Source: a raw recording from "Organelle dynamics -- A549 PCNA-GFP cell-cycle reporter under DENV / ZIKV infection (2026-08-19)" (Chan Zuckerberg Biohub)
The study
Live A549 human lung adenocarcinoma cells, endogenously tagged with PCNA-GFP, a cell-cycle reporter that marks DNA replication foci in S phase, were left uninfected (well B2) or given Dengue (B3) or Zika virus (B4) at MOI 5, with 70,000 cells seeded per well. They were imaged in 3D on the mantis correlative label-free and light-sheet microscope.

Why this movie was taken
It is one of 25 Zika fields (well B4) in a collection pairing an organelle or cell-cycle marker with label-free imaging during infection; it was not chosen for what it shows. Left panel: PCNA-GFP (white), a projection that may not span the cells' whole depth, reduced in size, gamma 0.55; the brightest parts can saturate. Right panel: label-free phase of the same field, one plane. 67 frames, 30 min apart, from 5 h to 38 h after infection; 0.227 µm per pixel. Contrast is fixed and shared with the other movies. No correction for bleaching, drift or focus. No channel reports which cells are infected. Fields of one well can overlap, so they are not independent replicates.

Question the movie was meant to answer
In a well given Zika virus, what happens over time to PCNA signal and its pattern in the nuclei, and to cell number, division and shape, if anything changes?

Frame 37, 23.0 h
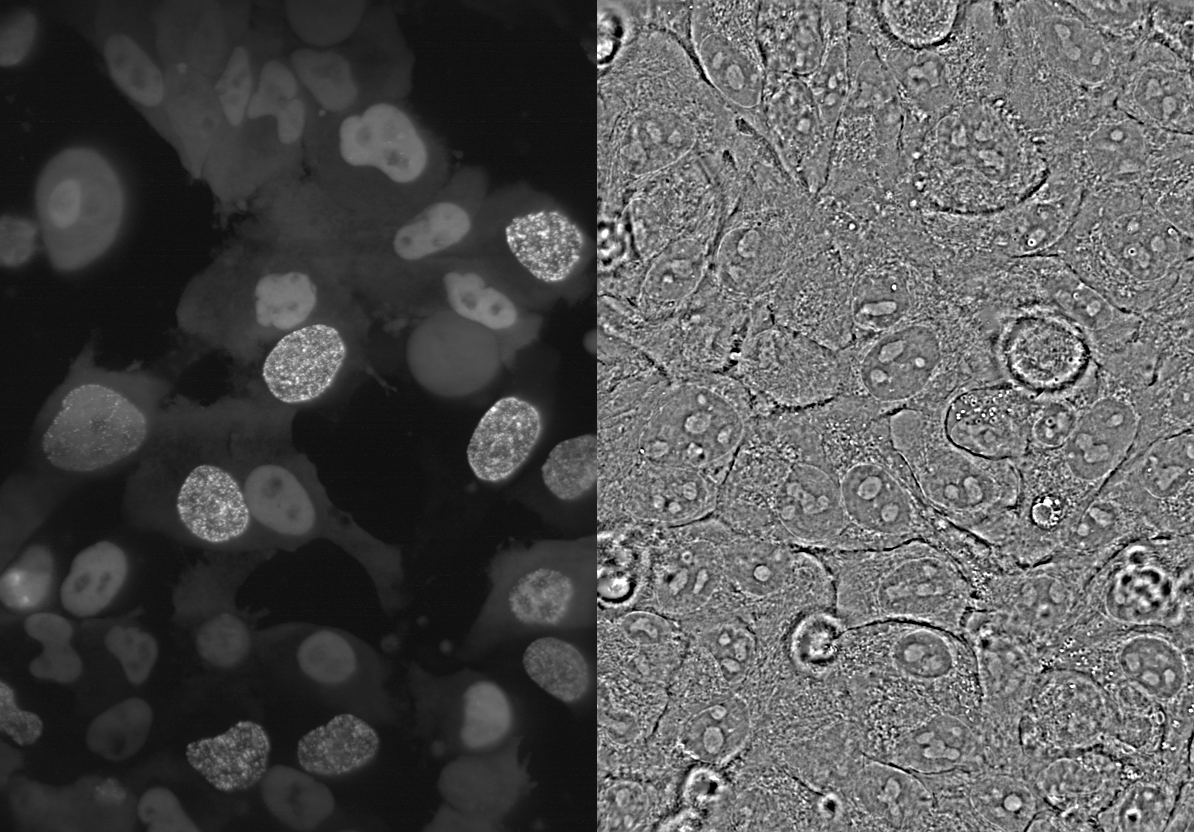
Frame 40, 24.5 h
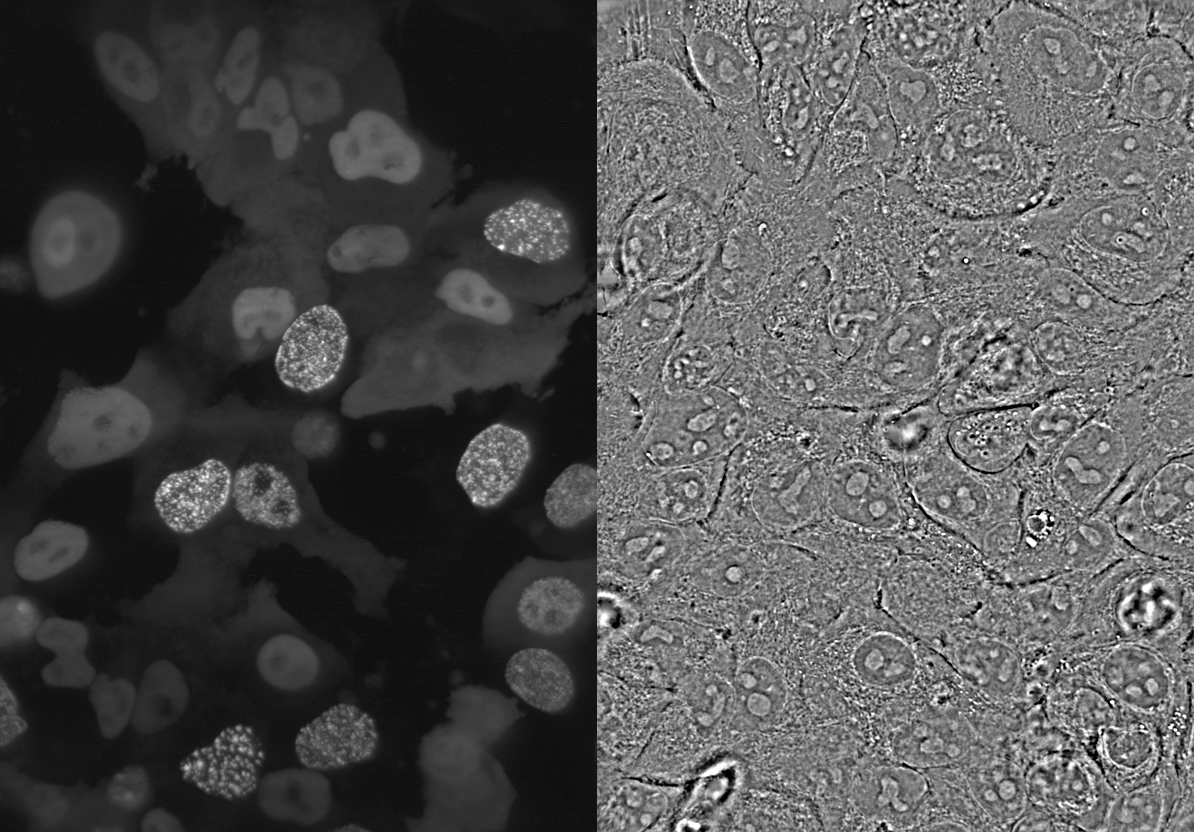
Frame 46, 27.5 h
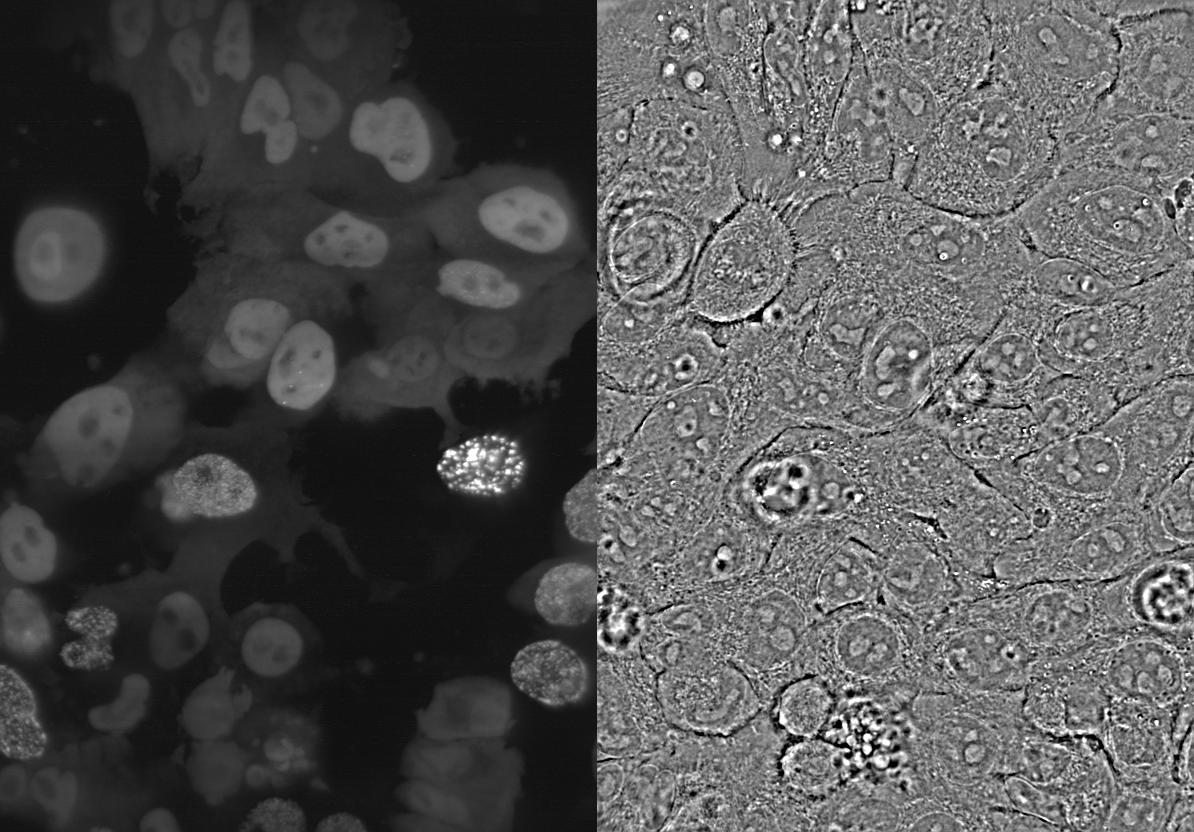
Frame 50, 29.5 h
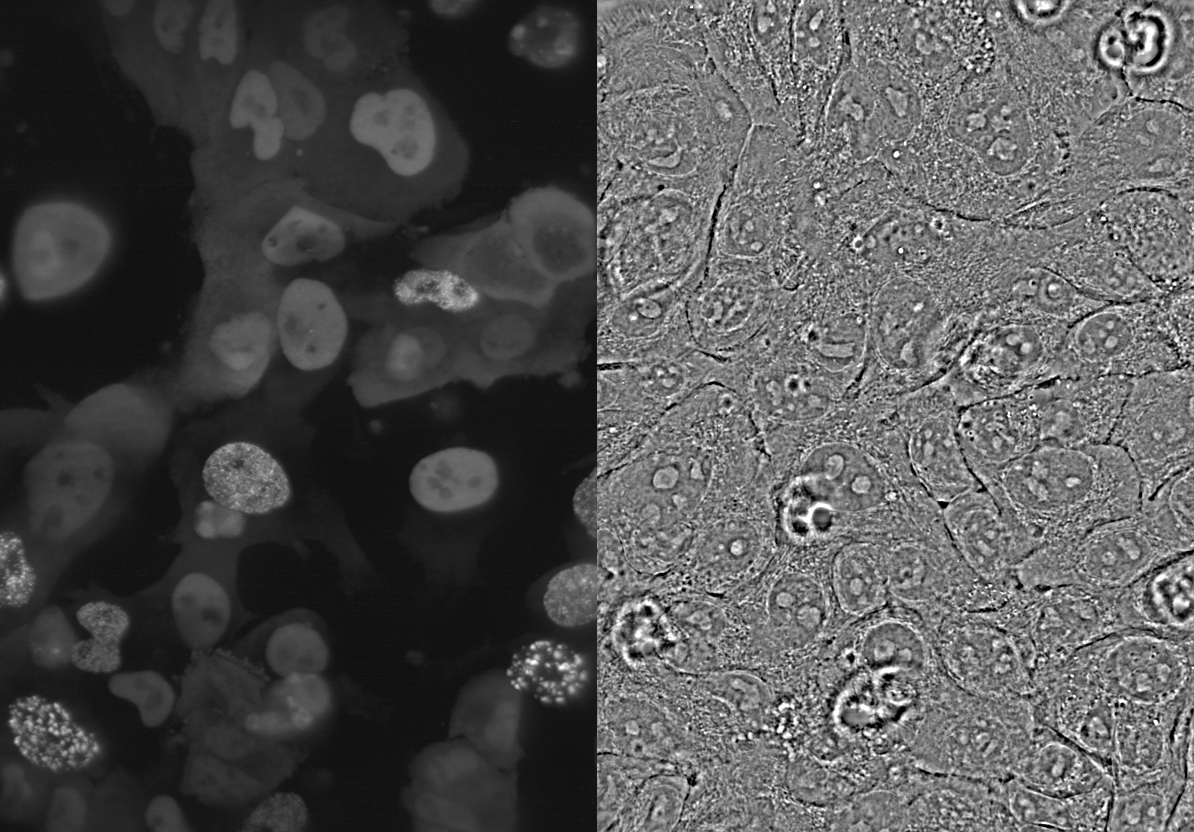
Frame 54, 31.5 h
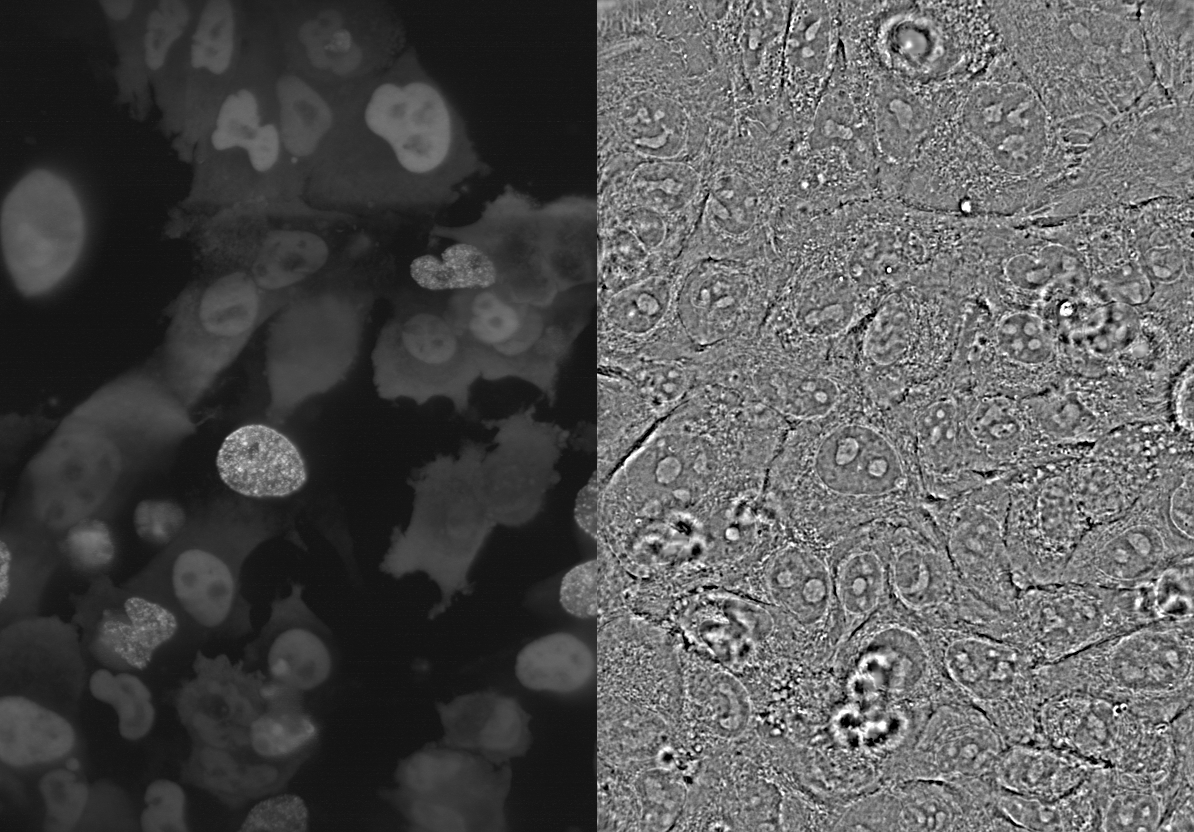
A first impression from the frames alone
One cell finishes S phase but does not enter mitosis for at least 15.5 h. This nucleus coarsens its PCNA, keeps a few late-S foci at 21.0-21.5 h and is smooth by 22.5 h. It then stays smooth, large, lobed and PCNA-rich, with clear nucleoli, to 38.0 h, and it is recognisable by shape in every sheet. Other followed cells passed G2 in about 1-3 h, so the summary's G2 range omits this outlier. Possible explanations are a checkpoint-held G2, withdrawal from G2 into a 4N G1-like state (A549 has wild-type p53), or a Zika effect in one cell. The nucleus was already misshapen when S began and S took about 15 h, which makes replication stress plausible. Infection is unmarked, so the cause is open.

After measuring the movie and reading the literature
One cell copied its DNA but never divided
In a Zika-treated well, one lung cancer cell finished copying its DNA at about 22 hours and had still not divided when filming ended nearly 16 hours later; five cells in the uninfected well also stayed undivided for at least 10 hours, so this one cell is no evidence of a virus effect.

The cause could not be tested: there is no p21, cyclin B1, DNA-content, damage or viral-antigen signal, and no unilluminated control. What follows is one cell, 1 of 13 scored S exits in its field.

The cell is real and was described accurately. At 5 h it is a small, lobed, PCNA-dim nucleus in a granular, bleb-edged cell. Foci appear at 7.0 h, the nucleus grows through a full S pattern, late-S foci fade at 21.5-22.0 h and it is smooth by 22.5 h. To 38.0 h it never rounds, divides or resumes replication foci. Texture stays flat (CV 0.047-0.058) and area rises 20%. Mean PCNA falls about 25%; integrated PCNA ends 11% lower after wandering up and down. The projection makes those totals unreliable, but it cannot make one lobed nucleus with the same nucleoli persist.

Within its field it is an outlier: twelve other nuclei left interphase 2-3 h after their last foci. A neighbour with the same blebbed edge and an equally lobed nucleus entered S half an hour to an hour earlier, left S about 1.5-2 h earlier and rounded at 23.0 h. Sisterhood is plausible, not shown.

The causal hints are not specific. Another nucleus here had a 15.0 h S and was in mitosis 2 h after its last foci; several uninfected nuclei took 14-17 h. Lobed nuclei divide and are common in daughters. Post-S dots occur in uninfected nuclei.

No Zika excess is seen. Nuclei undivided at least 10 h after S number 1 of 18 in two Zika fields and 5 of 25 in three uninfected fields of one well (descriptive Fisher p = 0.37). Several facts weaken the comparison. Four of the five come from one slow field, B_2_0004, where dividing cells took 2.5-8 h; they were followed only 10-13.5 h, and one did not grow. Only the B_2_0078 nucleus (about 18 h) matches the target's duration. A small Zika effect cannot be excluded.

The best reading is a sporadic prolonged G2 or withdrawal from G2. A p53/p21 basis is inferred from drug-treated A549 with tagged PCNA (PMC11876327), and a 4N G1-like outcome from damaged RPE1 (PMC12316910). PCNA cannot separate these, and 15.5 h cannot show permanence. The record reports nothing on it. What remains is an undrugged instance of a known kind of event, and a warning that long post-S delay occurs in these uninfected controls.

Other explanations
1. Zika effect in this cell (about 12%). For: Zika well; an outlier in its own field. Against: 17 of 18 scored nuclei in two Zika fields divided; 5 of 25 uninfected nuclei were also long; infection unmarked. In Zika-infected neural progenitors checkpoints were reported not activated and mitotic entry unscheduled, the opposite direction (PMC9093132; another cell type).
2. Replication stress as the cause (about 30%, may underlie the best explanation; untested). The reader's two clues are not specific: another nucleus here had 15.0 h S and was in mitosis at frame 48, and several B_2_0004 nuclei had S of 14-17 h; the equally lobed neighbour left S at about frame 32 and rounded at frame 37. Lobed daughters are common. For: persistent small post-S dots, though uninfected nuclei have them too.
3. Light dose or long imaging (about 20%, may overlap). For: the uninfected long cases left S after about 20-25 h of movie time. Against: most cells kept dividing. Not tested.
4. Missed division, identity swap, focus or projection artefact (under 2%): continuous shape, area and nucleoli.

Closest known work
Nearest: PMC11876327 (opened). Same: A549, endogenous tagged PCNA, G2 arrest read after S exit. There it follows aphidicolin (1 of 20 cells) or chemotherapy, where it is p21-dependent. Left as new: only an instance without added drug, in a virus-treated well and in uninfected fields, with no CDK2 or p21 readout.
PMC5364389 (opened): RPE1 with mRuby-PCNA; p53/p21-dependent G2 arrest after aphidicolin or Nutlin-3.
PMC12316910 (opened): RPE1; G2 damage leads to bypass of mitosis into tetraploid G1, the 4N alternative.
PMC7619399 (opened): cyclin E or aphidicolin stress gives p53-dependent mitotic bypass; those cells may re-replicate.
PMC6156224 (opened): damaged G2 cells withdraw through p21 and cyclin B1 nuclear translocation.
PMC9093132 (opened): Zika in neural progenitors gives unscheduled mitosis, not a G2 hold.
PMC5464964 (opened by keyword, no matching passage): endogenous PCNA as cell-cycle reporter.

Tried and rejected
Missed division or swap: rejected by track and images.
Saturation, repeated frames, frame-66 area drop: checked; the last is a segmentation split.
Automated post-S track length as the outcome: rejected, because tracks ran into daughters (B_2_0072 frame 9, a 58-frame track containing a mitosis); candidates were scored by eye on strips, by one unblinded reader.
False S exits (mid-S dips, apoptotic bodies, edge nuclei) were dropped by eye, so counts are approximate and mitosis times in sparse strips are bounded by 1-3 frames or so. S exits after frame 58 were not scored.
Not counted as long or divided: uninfected nuclei that left the field undivided (B_2_0004 frame 14, at least 8 h; B_2_0004 frame 35; B_2_0078 frame 15), and two Dengue nuclei that were undivided for 5-8 h and then died or were lost.
Long S as evidence of replication stress: not specific. An absence of any intensity step, claimed in my first draft, was withdrawn.

